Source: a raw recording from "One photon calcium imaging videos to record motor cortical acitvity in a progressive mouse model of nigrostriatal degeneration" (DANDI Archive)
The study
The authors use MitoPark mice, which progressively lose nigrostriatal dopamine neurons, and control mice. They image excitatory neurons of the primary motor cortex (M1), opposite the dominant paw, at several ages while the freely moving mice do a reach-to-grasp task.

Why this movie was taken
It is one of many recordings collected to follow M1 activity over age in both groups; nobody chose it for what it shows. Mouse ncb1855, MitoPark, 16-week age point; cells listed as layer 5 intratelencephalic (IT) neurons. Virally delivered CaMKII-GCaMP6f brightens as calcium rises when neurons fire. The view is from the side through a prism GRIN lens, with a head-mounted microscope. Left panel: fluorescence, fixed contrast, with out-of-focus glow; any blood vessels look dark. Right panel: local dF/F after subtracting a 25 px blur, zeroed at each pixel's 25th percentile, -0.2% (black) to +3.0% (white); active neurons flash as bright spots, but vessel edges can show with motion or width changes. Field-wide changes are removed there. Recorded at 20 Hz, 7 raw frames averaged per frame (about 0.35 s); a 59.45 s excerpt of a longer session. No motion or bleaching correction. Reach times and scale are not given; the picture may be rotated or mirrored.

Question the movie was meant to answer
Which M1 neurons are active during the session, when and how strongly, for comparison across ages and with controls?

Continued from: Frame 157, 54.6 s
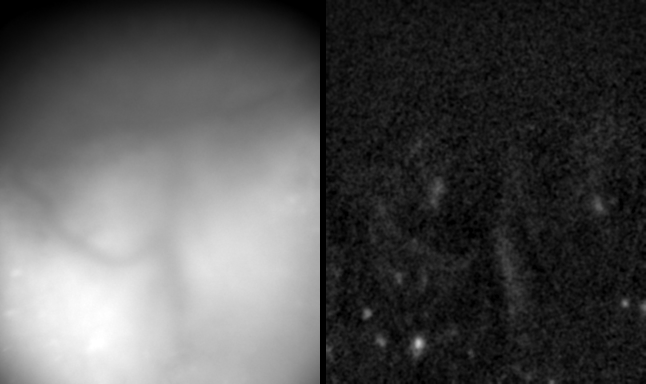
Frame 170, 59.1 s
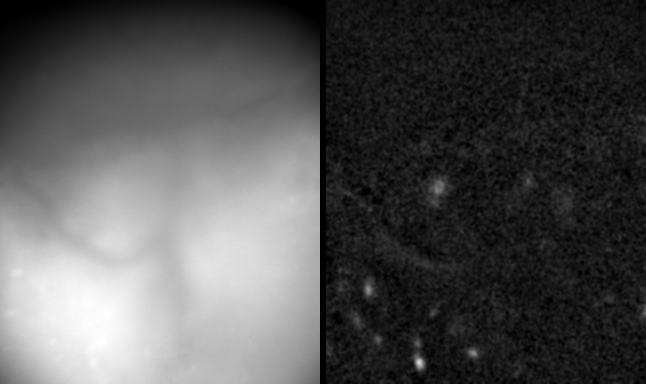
The strong layer 5 neuron deep in the bright tissue keeps firing before activity passes to its neighbours. Its GCaMP6f signal climbs from 54.6 s, reaches the top of the display scale around 55.6–56.3 s and is clearly weaker by 57.7 s, fitting a sustained spike train that then slowed or stopped. A cell just beneath it emerges at 57.7 s and is the brightest by 59.1 s; both are visible together, so this is not displacement.

Toward the side edge, another neuron rises from 56.0 s to a peak at 57.7–58.4 s, then dims. One near the foot of the vertical vessel appears at 55.3 s, peaks at 56.7 s and stays visible to 59.1 s, longer than indicator decay alone, suggesting repeated spikes.

The tissue sits displaced sideways for most of 54.9–58.4 s, the longest such episode in the movie, so the vessel bands and faint edge streaks are unreliable then. The compact bursts rise and fall on their own schedules while the displacement persists, so they are probably real. The signal above the curved vessel brightens at 57.7 s and remains as a rounded spot at 59.1 s, when the vertical-vessel streak has vanished, which supports an active, slightly out-of-focus neuron.

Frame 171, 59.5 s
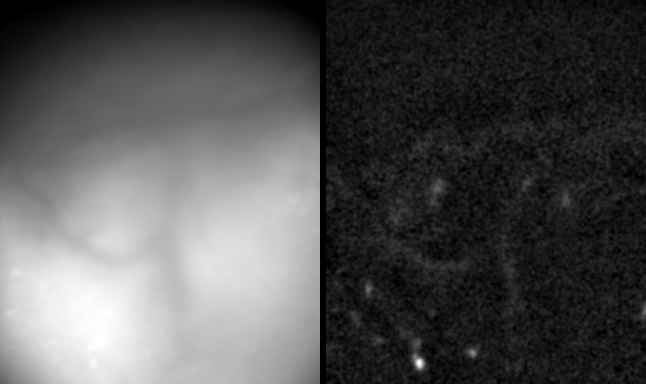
As the excerpt ends, layer 5 firing persists mainly in one neuron in the bright tissue below the curved vessel while most others quieten. That neuron, already the brightest at 59.1 s, is at least as bright at 59.5 s, so it is probably still spiking, and the one near the foot of the vertical vessel dims only slightly. The neuron toward the side edge and the out-of-focus one above the curved vessel both dim, as GCaMP6f would if their firing had slowed or stopped, and several weaker cells nearly disappear.

The vertical-vessel streak returns and the curved vessel's outline shifts, so slight tissue movement may exaggerate these losses in a single 0.35 s step. It also leaves the soft patch beyond the vertical vessel, now tightened into a small spot, uncertain as firing. With no later frames, neither the decay of these signals nor the end of the persistent burst can be confirmed.

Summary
Layer 5 intratelencephalic neurons turn spike bursts into calcium entry, which GCaMP6f reports as flashes that outlast the spikes; isolated flashes here fell by half in about 0.5–0.8 s. Throughout the minute, activity was sparse and kept changing hands: a few neurons were bright at a time, mostly below the curved vessel, toward the side edge and beyond the vertical vessel. Some fired brief bursts repeatedly, such as one cell peaking at 7.0, 10.1 and 13.6 s. Others stayed elevated much longer, implying continued spiking: a lower-edge cell that climbed from about 18.9 to 22.0 s, a side-edge cell with repeated bursts at 26–31 s, and a deeper cell around 55–57 s. Firing nearly stopped at 35.7–36.7 s, then resumed. One neuron was still bright at 59.5 s.

Neighbours often overlapped, perhaps through shared input, but most kept their own timing. Cells are so crowded that some apparently long signals were two neurons in turn, as at 0.7–5.6 s and 45.5–47.2 s. Sideways tissue movement, at most about a tenth of a cell width, repeatedly gave the vertical vessel paired bright and dark bands, for example at 17.1, 26.9 and 48.3 s and through most of 54.9–58.4 s, making weak signals then less certain. MitoPark dopamine loss could shape this activity, but the movie cannot show it.

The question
Partly. The movie shows which visible neurons brighten, roughly when, and their relative calcium strength. The clearest evidence comes when vessel artefact is weak: the flare at 31.8 s, the paired side-edge bursts at 45.5–46.5 s, and the lull at 35.7–36.7 s. Strong compact bursts also survive when the small movements are corrected; at 17.1 and 48.3 s movement blurs the answer for weak cells. Strength is only approximate, because dF/F is local, blur-subtracted and clipped for display at the strongest peaks, and neighbours can blend; it does not give spike counts. Silent neurons and those out of focus are missed. With one animal, one age and no reach times, the movie cannot link activity to movement or compare ages or groups.

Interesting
1. Neighbouring neurons fired in partly overlapping succession (19.2–19.6 s; 39.2–42.3 s). This could reflect shared input or local circuit sequences, or simply chance among independently firing cells. I am confident of the alternation, not of any coordination: the number of active cells did not vary significantly more than when each cell's timing was shuffled. After source extraction over the whole session, repeat the shuffle test and align activity to reaches.

2. A near-silent lull (35.7–36.7 s) separated active periods. It may mark a behavioural pause or a drop in common drive. I am moderately sure firing fell, since vessel artefact was weak, but shuffled timing gave quiet spells as long in about 2–10% of trials, so chance is not excluded. A clip from the same mouse at 20 weeks also has near-silent moments and two control clips do not, but more cells are visible in the controls, so this is not evidence of disease. Test whether lulls recur with video-scored immobility, matching cell numbers across mice.

3. A few cells near the side edges look bright in raw fluorescence throughout. At least two never flashed clearly in this minute, while another fired one of the strong bursts near 46.2 s, so a bright resting signal does not by itself mean a silent or unhealthy cell. They could have high expression, raised resting calcium or steady firing, or just lie in better focus. I am unsure which. Compare them across ages, check histology for nuclear GCaMP filling, and measure resting calcium with a lifetime or ratiometric indicator.

